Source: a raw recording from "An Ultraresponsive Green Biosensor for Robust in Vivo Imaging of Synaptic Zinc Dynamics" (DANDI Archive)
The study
Many cortical synapses release zinc with glutamate. The authors test whether hpGRISZ, a genetically encoded green sensor that brightens with extracellular (synaptic) zinc, can report sound-evoked zinc in mouse auditory cortex in vivo.

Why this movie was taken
It is one of several mice imaged before and after infusion of the extracellular zinc chelator ZX1; ACSF infusion is the control in other mice. Male PV-Cre mouse, P61, AAV-delivered sensor in neurons of right auditory cortex; wide-field, 470 nm excitation. Top row: before ZX1 (26 trials). Bottom row: after (26 trials), begun 126 min after the top row's ended. Left: fluorescence, separate contrast per row. Right: dF/F against the 1 s before sound, shared contrast: mid-grey none, white about +0.8%, black about -0.8%. Broadband sound (6-64 kHz, 60 or 70 dB pooled, 100 ms) starts at 1.5 s in both rows. Clip 0-8.4 s, 85 frames, about 0.1 s apart (two 20 Hz frames averaged). No scale given. Trials are averaged (change panels: middle half of trials per pixel, spatially smoothed, dim pixels damped), so single trials cannot be seen. Bleaching, movement, stray light and blood flow are uncorrected. Orientation may be altered.

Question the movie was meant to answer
Does fluorescence change after the sound, where and when, and does any change differ between the rows before and after ZX1?

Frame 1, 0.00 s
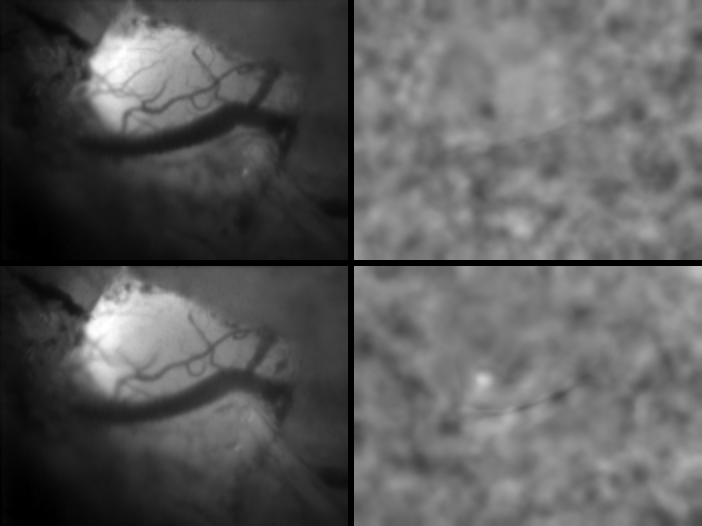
Auditory cortex is at rest here, 1.5 s before the sound. Its neurons carry hpGRISZ, which reports zinc outside the cell, and the brightest patch, above the large surface vessel, is probably where sensor expression and optical access are best. Vessels look dark because haemoglobin absorbs both the excitation and the emitted light.

From other work, the transporter ZnT3 loads zinc into vesicles of many cortical glutamatergic neurons. Sound should drive cortex through the thalamus. Thalamic inputs were long thought to lack zinc, but part of the auditory thalamus sends zinc-releasing terminals to cortical layer 1 (PMC10256168), so zinc could come from them as well as from the intracortical terminals recruited next. Released zinc inhibits NMDA receptors, among other targets. ZX1 should capture it before the sensor does, so a zinc-dependent rise should shrink in the lower row. ZX1 also weakens principal neurons' responses to sound (PMC5876454), however, so a zinc-independent activity signal could shrink too.

Neither row shows an organised cortical response. Change is patchy around zero, with only a faint, even lift over the upper row's bright cortex. Thin paired light and dark lines along the large vessel, stronger after ZX1, suggest slight vessel or brain movement; a small bright spot in the lower row's cortex is also pre-sound and cannot be evoked. Fine surface branches are less distinct after ZX1, perhaps from altered focus or tissue clarity. Resting zinc cannot be compared between rows, whose contrast differs.

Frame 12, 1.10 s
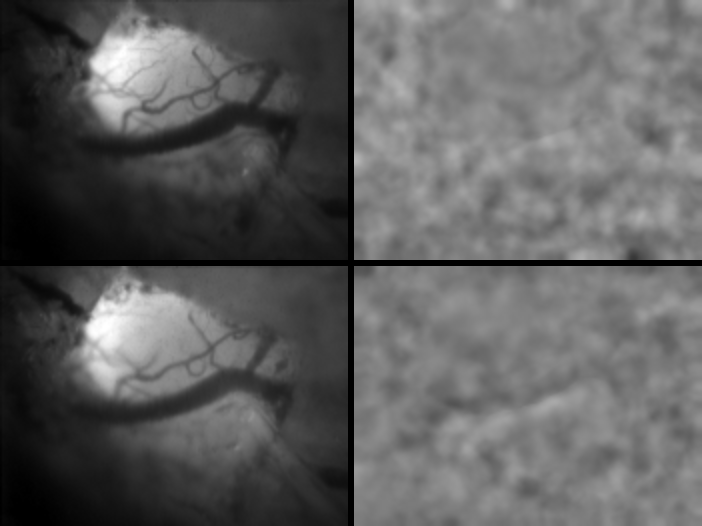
Auditory cortex remains at rest, with no sign of coordinated zinc release before the sound in either row. Sensor-expressing cortex stays close to zero, and the earlier faint lift over the upper row's bright patch has gone, so it was not sustained signalling. Part of this flatness is built in, because the second half of the interval belongs to the baseline itself.

After ZX1, the small bright spot lasts about 0.2 s and is gone by 0.4 s. One focus that does not recur looks more like residual local noise or movement than zinc release.

The large vessel's border keeps shifting instead: its thin line is dark at first, light by 0.4 s, almost absent at 0.9 s and light again now, most clearly after ZX1. Such reversals fit small back-and-forth displacement, probably from breathing or pulsation left over after averaging. A sound-evoked zinc signal should therefore be sought across the cortex, away from this border.

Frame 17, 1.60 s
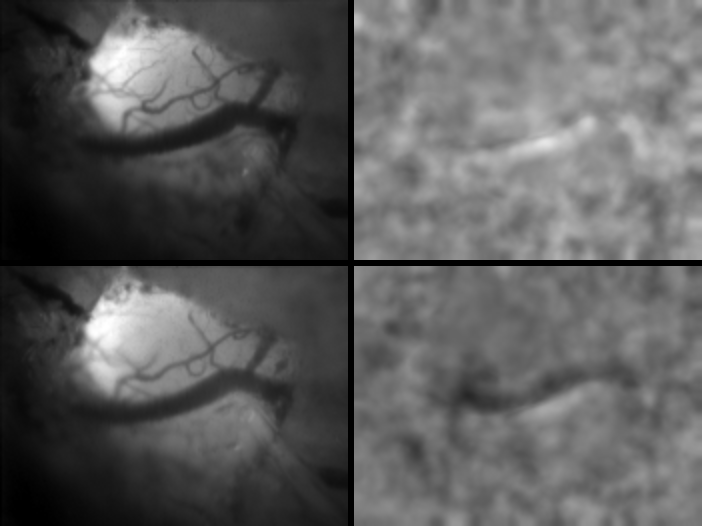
Auditory cortex and the animal's body probably both start to respond within about 0.1 s of the sound. Through 1.4 s cortex stays near zero before ZX1. By 1.6 s, tissue on both sides of the large vessel has lifted diffusely by 0.1-0.2%, several times its resting variation, and much of this lies away from any vessel edge. That is early enough for zinc released during the first cortical volley, though it is still one weak frame.

At the same moment the large vessel's edge changes stand out from most of those at rest. In both rows the side facing the bright cortex darkens (only thinly before ZX1) while part of the opposite border lightens, fitting a small displacement toward that cortex. Simple dilation should darken both borders. In other mice, sounds trigger whisker movements 67-100 ms after onset, accompanied by subtle whole-body twitches (PMC13326863), so a similar twitch is likely here, though the mouse's behaviour is not shown.

After ZX1, the same tissue is about 0.1% darker instead. The row difference is in the direction expected if ZX1 captures synaptic zinc, but the lower row had already begun to darken at 1.4 s, before the sound, so part of it is probably slow drift.

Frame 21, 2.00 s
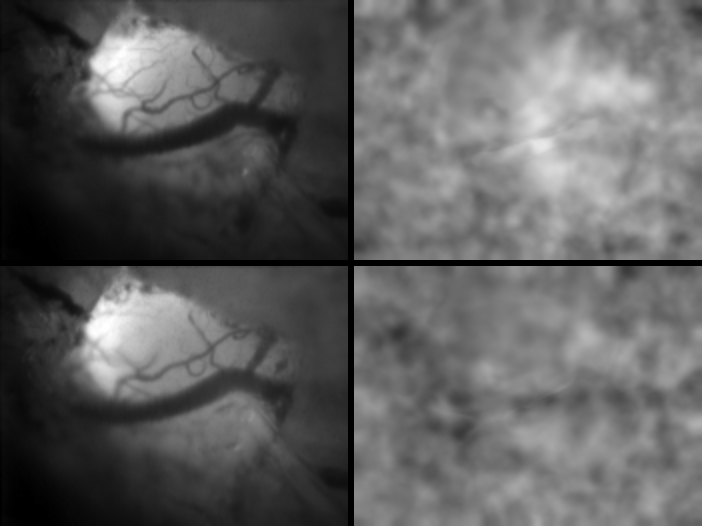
Auditory cortex now gives its first organised response to the sound. Before ZX1, the diffuse lift that began at 1.6 s grows steadily, from about 0.2% at 1.7 s to 0.3% at 1.9 s, and reaches about 0.4% at 2.0 s, 0.5 s after onset. The large vessel is back close to its resting position by 1.7-1.9 s, so the early twitch does not explain the rise.

The response is not strongest where hpGRISZ is brightest. It lies toward the vessel's branching end and spills across the vessel into dimmer tissue, suggesting a sound-responsive territory, blurred by scattered light. Recurrent intracortical terminals, perhaps joined by zinc-containing thalamic ones, are probably releasing zinc there.

After ZX1, the slight darkening eases and only a faint lift, about 0.1% at 2.0 s, appears in part of the same territory, while the vessel border stays dark. This weaker and slightly later rise fits zinc capture. Activity-driven flavoprotein autofluorescence could rise similarly under this excitation; added blood would instead darken tissue and might mask part of the response after ZX1.

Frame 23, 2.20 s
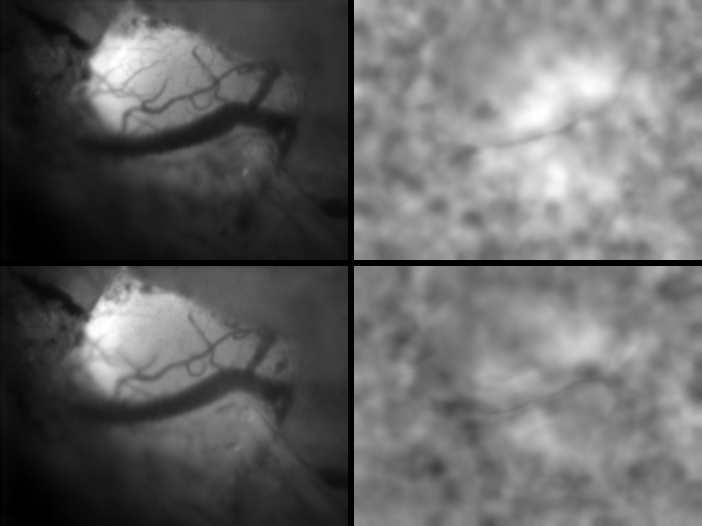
Auditory cortex sustains its response, so the rise at 2.0 s was not a single-frame fluctuation. Before ZX1, the territory near the vessel's branching end jumps to about 0.6% at 2.1 s and holds it at 2.2 s, with its core nearing +0.8% about 0.6 s after the sound ended. Continued recurrent firing, slow zinc clearance and slow sensor unbinding could each prolong the signal; this average cannot separate them.

After ZX1, a matching but weaker rise builds in that cortex to about 0.25% at 2.2 s, some two-fifths of the upper row's. Sound therefore still engages this territory, and the reduction fits partial zinc capture. The remainder could be zinc that escapes the chelator or zinc-independent autofluorescence. Hours of elapsed time, bleaching, a changed cortical state or weaker firing under ZX1 could also shrink the response.

The vessel's far border flares at 2.1 s before ZX1 and subsides by 2.2 s, whereas nearby cortex stays raised. The vessel shifts toward the bright cortex in that one frame and then returns, so the flare is movement, not a surge of zinc.

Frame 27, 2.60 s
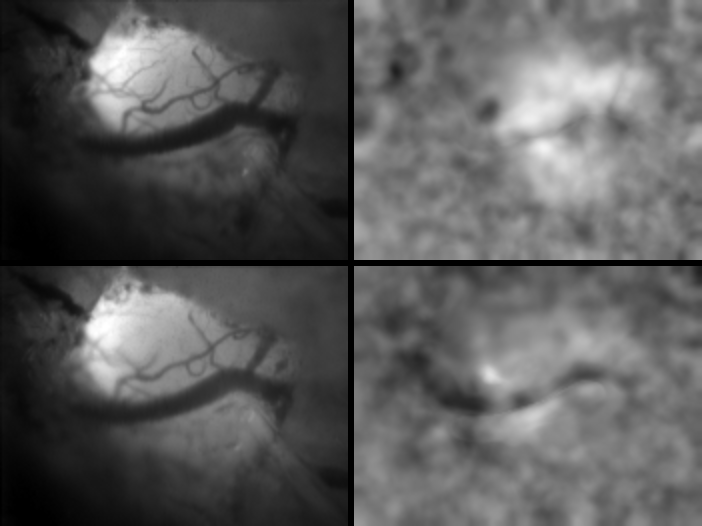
Auditory cortex reaches its greatest sound response before ZX1 at about 2.4-2.5 s, then weakens by about a quarter at 2.6 s, 1 s after the sound ended, with raised tissue still on both sides of the vessel. Because the dimmer side rises too, one responsive territory probably lies beneath the vessel. Darkening at the vessel's branching end by 2.6 s may be early vascular change or displacement.

After ZX1, the weaker rise fades sooner, from about 0.25% at 2.3 s to about 0.1% at 2.5 s, with a slight rebound at 2.6 s. Less zinc reaching the sensor could explain this, but from 2.5 s the vessel's cortex-facing edge darkens strongly while part of its far edge lightens. Both edges have moved the same way, toward the bright cortex, so this late comparison is less secure.

I earlier treated the small bright spot as non-recurring, but a similar spot now stays lit from 2.3 to 2.6 s, with a dip at 2.5 s. Before ZX1, the matching place is dark. Opposite changes at a bend in a small surface vessel suggest local vessel movement or blood flow, not zinc release.

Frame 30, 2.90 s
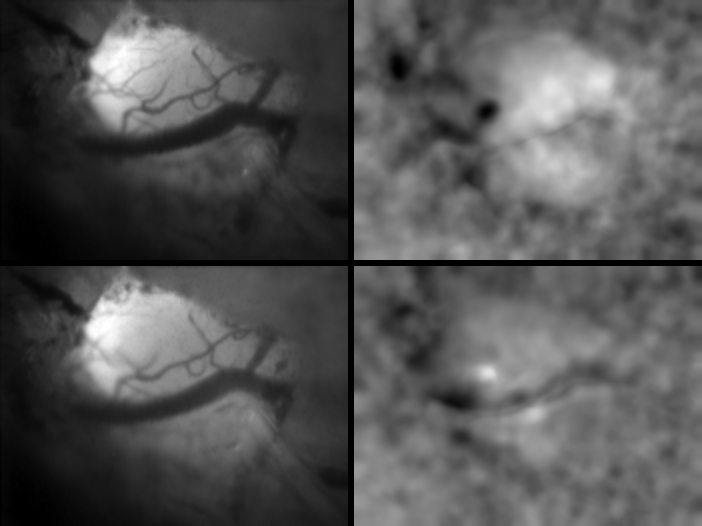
Auditory cortex keeps its response before ZX1 1.4 s after sound onset, long outlasting the 100 ms sound. It recovers to nearly its peak at 2.7 s, then falls by about a third to 0.4% at 2.9 s, with tissue still raised on both sides of the vessel. Zinc clearance, sensor unbinding and fading activity would each lower the signal over such a time.

After ZX1, vessel-edge displacement eases at 2.7-2.8 s, yet cortex shows only a faint, broad lift of 0.1-0.2%. The difference between rows therefore does not depend on that displacement, though time and cortical state remain alternatives to zinc capture.

Vessels are probably now contributing more. At the small vessel's bend, the dark spot before ZX1 deepens at 2.8-2.9 s while its bright counterpart after ZX1 persists, so both are sustained, not flickering. Darkening also gathers around the bright cortex's margin, near the large vessel's end away from its branches, in both rows by 2.9 s. Before ZX1 it has grown steadily since about 2.6 s, roughly 1 s after the sound, as a local increase in blood would. The branching-end darkening I suggested might be vascular mostly fades by 2.7 s, making transient displacement likelier.

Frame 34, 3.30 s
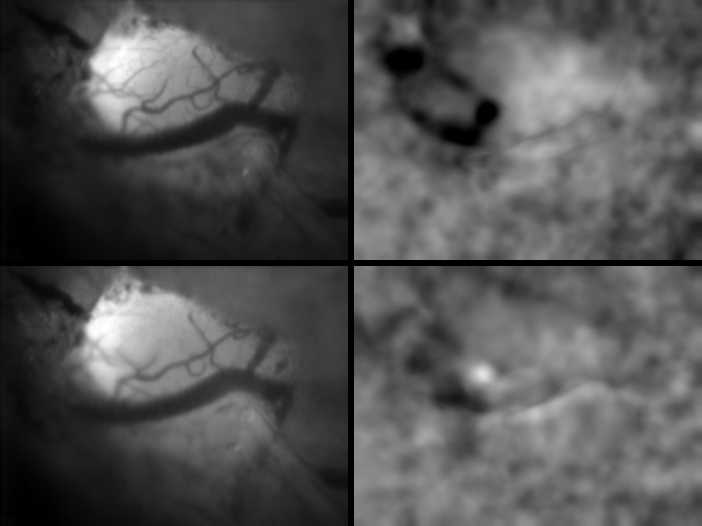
Auditory cortex begins to recover before ZX1, about 1.5-1.8 s after sound onset. The response is still above 0.4% at 3.0 s, then declines steadily to about 0.2% by 3.3 s, when tissue across the vessel has only patchy lift and the cortex-facing core remains moderately raised. Falling recurrent activity, zinc clearance and sensor unbinding could all contribute.

Added blood probably hastens the decline. Darkening near the small vessel's bend and the large vessel's unbranched end intensifies, joining into a partial ring at the bright cortex's margin by 3.3 s, and the field as a whole dims by about 0.2%. This began about 1 s after the sound and grew smoothly, and vessel displacement in these frames is far too small to produce it, so haemoglobin absorption fits better than movement. In awake mice, uncorrected green fluorescence likewise falls below baseline about 2 s after a stimulus as blood flow rises (PMC5759369). The sharp bright rim along the vessel at 3.0-3.1 s is still probably movement.

After ZX1, cortex stays near zero to faintly raised, and the row difference persists but narrows because the upper row is falling. The bend stays bright and the margin, already dark, does not deepen similarly.

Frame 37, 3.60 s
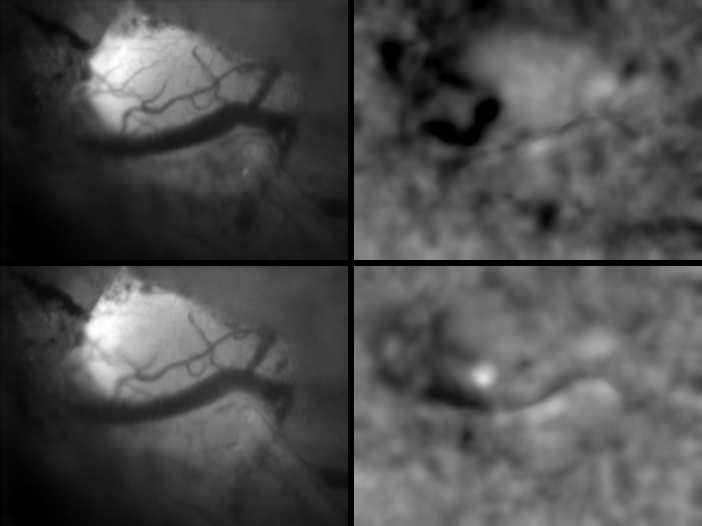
Auditory cortex before ZX1 is back near its resting level by 3.6 s, 2.1 s after sound onset. The core still looks like a soft, even lift, but mainly because everything around it has darkened. Tissue across the vessel is near zero or slightly below, with dark patches that shift between 3.4 and 3.6 s and so look more like noise than individual vessels filling. The zinc-related signal is probably decaying while added blood hides some of what remains.

That dimming approaches its deepest here, about 0.5% in the ring at the bright cortex's margin and 0.3% across the field. The ring reshapes, but its slow growth and lack of matching vessel displacement keep blood the likelier cause.

After ZX1, cortex is near zero to faintly raised, so little row difference remains. By 3.5-3.6 s both rows show a small lift beside the same branch of the large vessel. Its similar strength suggests movement or a vascular effect rather than zinc the chelator could remove.

At 3.4 s after ZX1, the large vessel darkens between two lightened borders, then returns by 3.5 s to a dark cortex-facing edge and light far edge. This is too brief for a change in vessel tone, so displacement is likelier.

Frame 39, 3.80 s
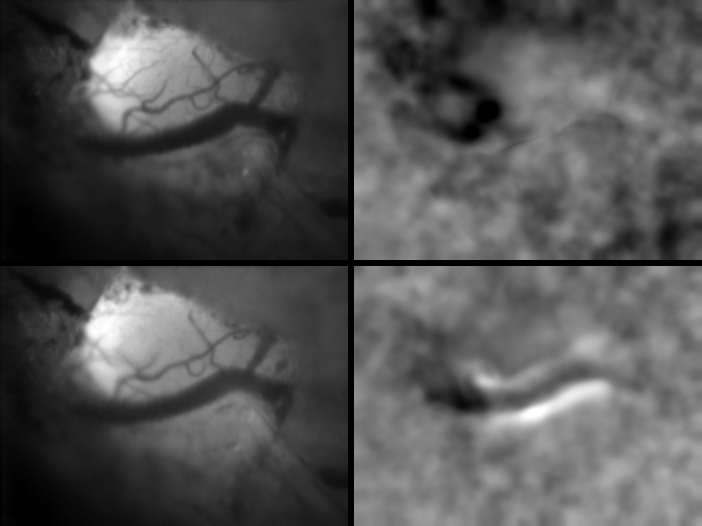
Auditory cortex is at its resting level before ZX1, 2.3 s after sound onset, and the bright patch beside it is about 0.3% below. The core's faint, patchy lift at 3.8 s is a lift only against dimmer surroundings. This fits zinc clearing and unbinding from hpGRISZ beneath a blood-related dimming that is deepest about now. After ZX1, cortex away from the vessels is near zero, so no clear row difference remains to attribute to chelation.

The strongest change is now at the large vessel after ZX1. From 3.7 s its interior darkens while its borders lighten, the far one most. Both edges shift together toward the bright cortex by about a twentieth of a camera pixel, and the vessel's width is unchanged within a fraction of a percent. The brain has therefore moved sideways; constriction is not needed, and a focus change adds little. Its return after 3.4 s favours repeated body or breathing movement.

The bright spot at the small vessel's bend stretches into the near border and dims, so at least part of it is probably local vessel movement. Before ZX1, the dark ring softens only slightly and vessel position barely changes, which supports added blood.

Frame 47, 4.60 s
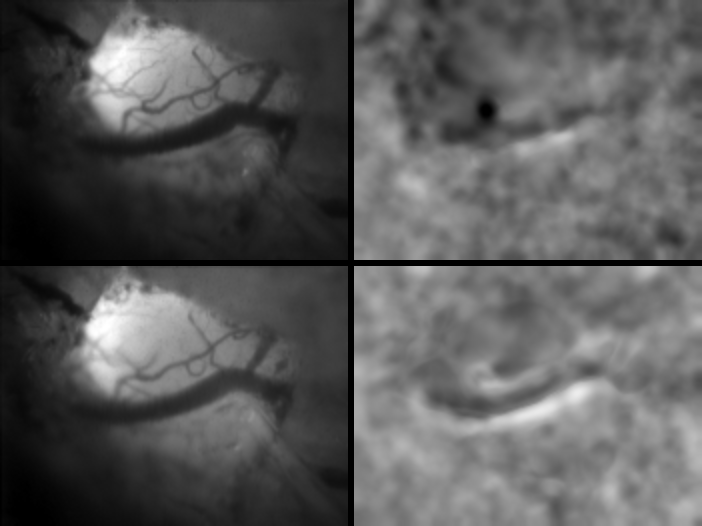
Auditory cortex has finished its sound response. Before ZX1, the responsive tissue lies slightly below its resting level, by about 0.05-0.1%, through most of 4.1-4.6 s, consistent with zinc having cleared and left hpGRISZ while blood still absorbs light. After ZX1, the same tissue is instead slightly above rest, about 0.15% at 4.1-4.3 s and under 0.1% by 4.6 s. The rows have thus crossed, and chelating zinc would not by itself raise the lower one; a deeper blood-related dimming before ZX1 is the simpler explanation, though drift could add.

After ZX1, the large vessel keeps its dark interior and light borders throughout, and by 4.6 s the dark band spreads along its cortex-facing side. Its two edges stay displaced together with no change in width. A pattern held for almost a second is too steady for the breathing I suggested; a sustained posture shift is likelier. A weaker dark-light pair before ZX1 at 4.6 s shows that such displacement needs no chelator.

Before ZX1, the dark ring eases by about a third from its deepest, leaving mainly a compact spot at the small vessel's bend. This slow recovery fits blood draining, not zinc.

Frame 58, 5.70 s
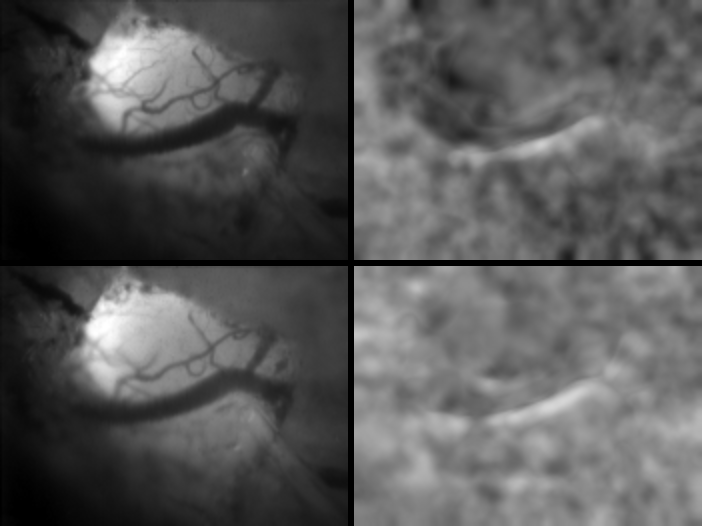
Auditory cortex stays at its post-response level, with no second wave of zinc signal in either row. Before ZX1, the responsive tissue is close to rest, but the brightest expression patch remains 0.2-0.3% below its pre-sound level. Tissue across the vessel, toward its branching end, is also patchily dark, as it has been since about 3.5 s. Lingering blood or bleaching could cause this, but the low signal there makes noise hard to exclude. After ZX1, cortex is near zero.

Before ZX1, the dark spot at the small vessel's bend gives way to a partial ring at 4.8 s and is much fainter by 5.2-5.3 s. Margin darkening has fallen to less than half its maximum by about 5.0 s and then partly returns by 5.7 s. Bend, margin and whole field rise and fall together, unrelated to vessel position, which favours blood volume over displacement. The large vessel's dark-light pair comes and goes separately, returning at 5.7 s, which fits renewed sideways movement.

After ZX1, the large vessel's interior darkening stays strong through 5.2 s and largely relaxes by 5.7 s, as its shift toward the bright cortex falls by more than half. Its width does not change, so the posture shift is reversing and narrowing is not needed.

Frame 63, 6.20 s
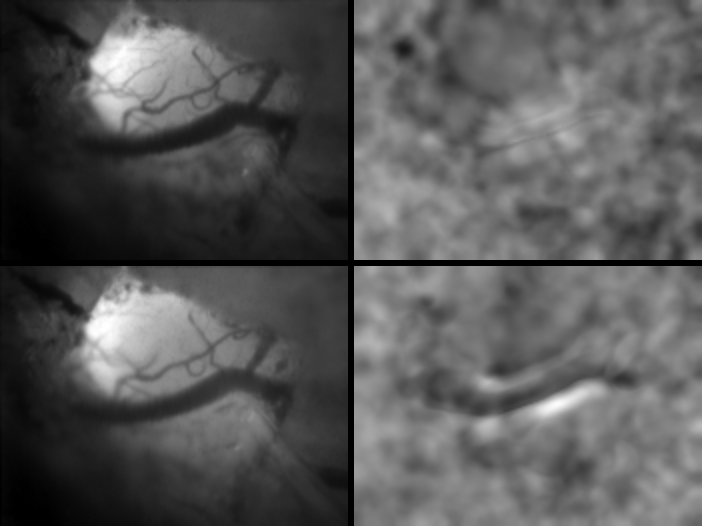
Auditory cortex shows no convincing second zinc response 4.2-4.7 s after sound onset. Before ZX1, a faint lift spans the mid-part of the large vessel at 6.2 s, within the earlier responsive territory. It only brings that tissue back to its resting level, is barely above the surrounding patchiness and crosses the vessel itself, so it needs to persist before it could suggest renewed release.

The brain surface moves differently in the two averages. Before ZX1, the vessel's light far border collapses by 5.9 s as the vessel returns to its resting position. The dark arc at the bright cortex's margin loses its sharp outline by 6.2 s, but the margin and the bright patch are still about 0.25% below rest, so the dimming has softened rather than reversed. Residual blood or bleaching fits this better than displacement.

After ZX1, the vessel's interior darkens again from 5.9 s and its far border brightens strongly by 6.1-6.2 s, while the spot at the small vessel's bend flares at 6.0 s and then fades. The vessel has shifted again toward the bright cortex, so the reversal I inferred at 5.7 s was only a pause. Repeated posture shifts explain this, and it occurs without a matching rise in cortex.

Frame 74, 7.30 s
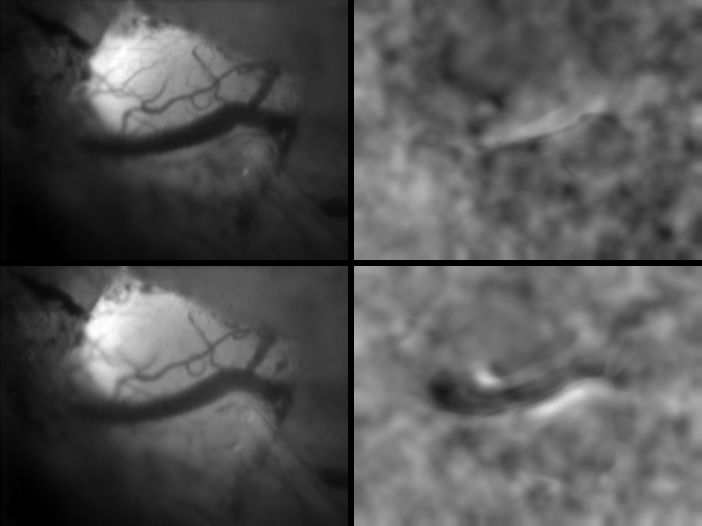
Auditory cortex stays at its post-response level, 5.8 s after sound onset, with no second zinc signal in either row. The faint lift at 6.2 s before ZX1 flickers until about 6.6 s, then narrows to a strip that by 7.3 s follows the large vessel, while the bright cortex remains about 0.2% below rest. Blood carries no sensor, so this strip is better explained by slight displacement than by renewed release. After ZX1, the same cortex is only slightly dark.

The vessel changes oppositely in the two rows: before ZX1 its interior lightens above a thin dark far edge, whereas after ZX1 its interior is dark beside a light far border. The vessel has in fact moved in opposite directions, slightly away from the bright cortex before ZX1 and further toward it after. The two sessions therefore differ in movement as well as in zinc.

After ZX1, the far border dims at 6.6 s, when the shift eases, and recovers by 6.8 s. The interior deepens toward the unbranched end through 7.1 s, then partly relaxes as the small vessel's bend flares. These reversals track the vessel's position, so repeated movement accounts for most of the darkening.

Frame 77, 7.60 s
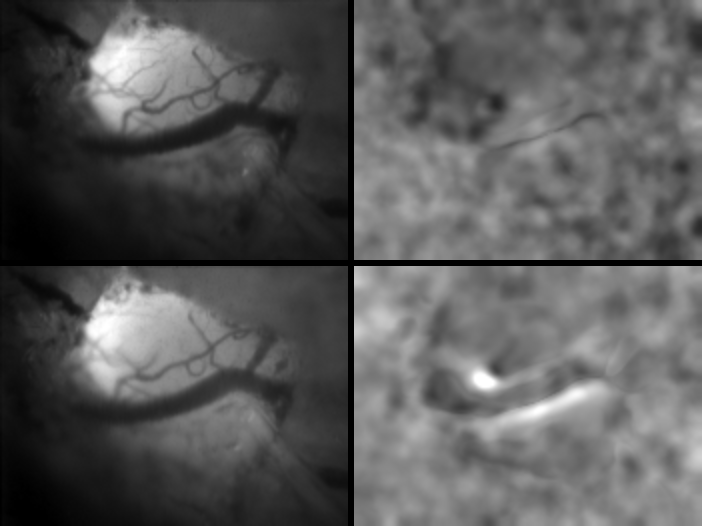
Auditory cortex stays at its post-response level 6.1 s after sound onset, so neither row shows renewed zinc release. Before ZX1, the light strip along the large vessel fades by 7.6 s to a thin dark line at its far edge. This loss within 0.3 s supports displacement over the renewed release I considered at 6.2 s. Patchy darkening builds again around the bright cortex's margin near the small vessel's bend, where a slow rise in blood remains likelier than a shift.

After ZX1, the vessel's dark interior weakens sharply within 0.1 s at 7.4 s and only partly returns. Its displacement toward the bright cortex drops by about a third in the same frame and then rebuilds, so movement accounts for the change. The far border meanwhile brightens and lengthens toward the unbranched end, and the bend's bright spot intensifies, gaining a small dark partner by 7.6 s. Such pairing points to a shifting vessel. The large vessel's width has not changed measurably, so narrowing is not needed, and zinc is an unlikely source because nearby cortex does not rise.

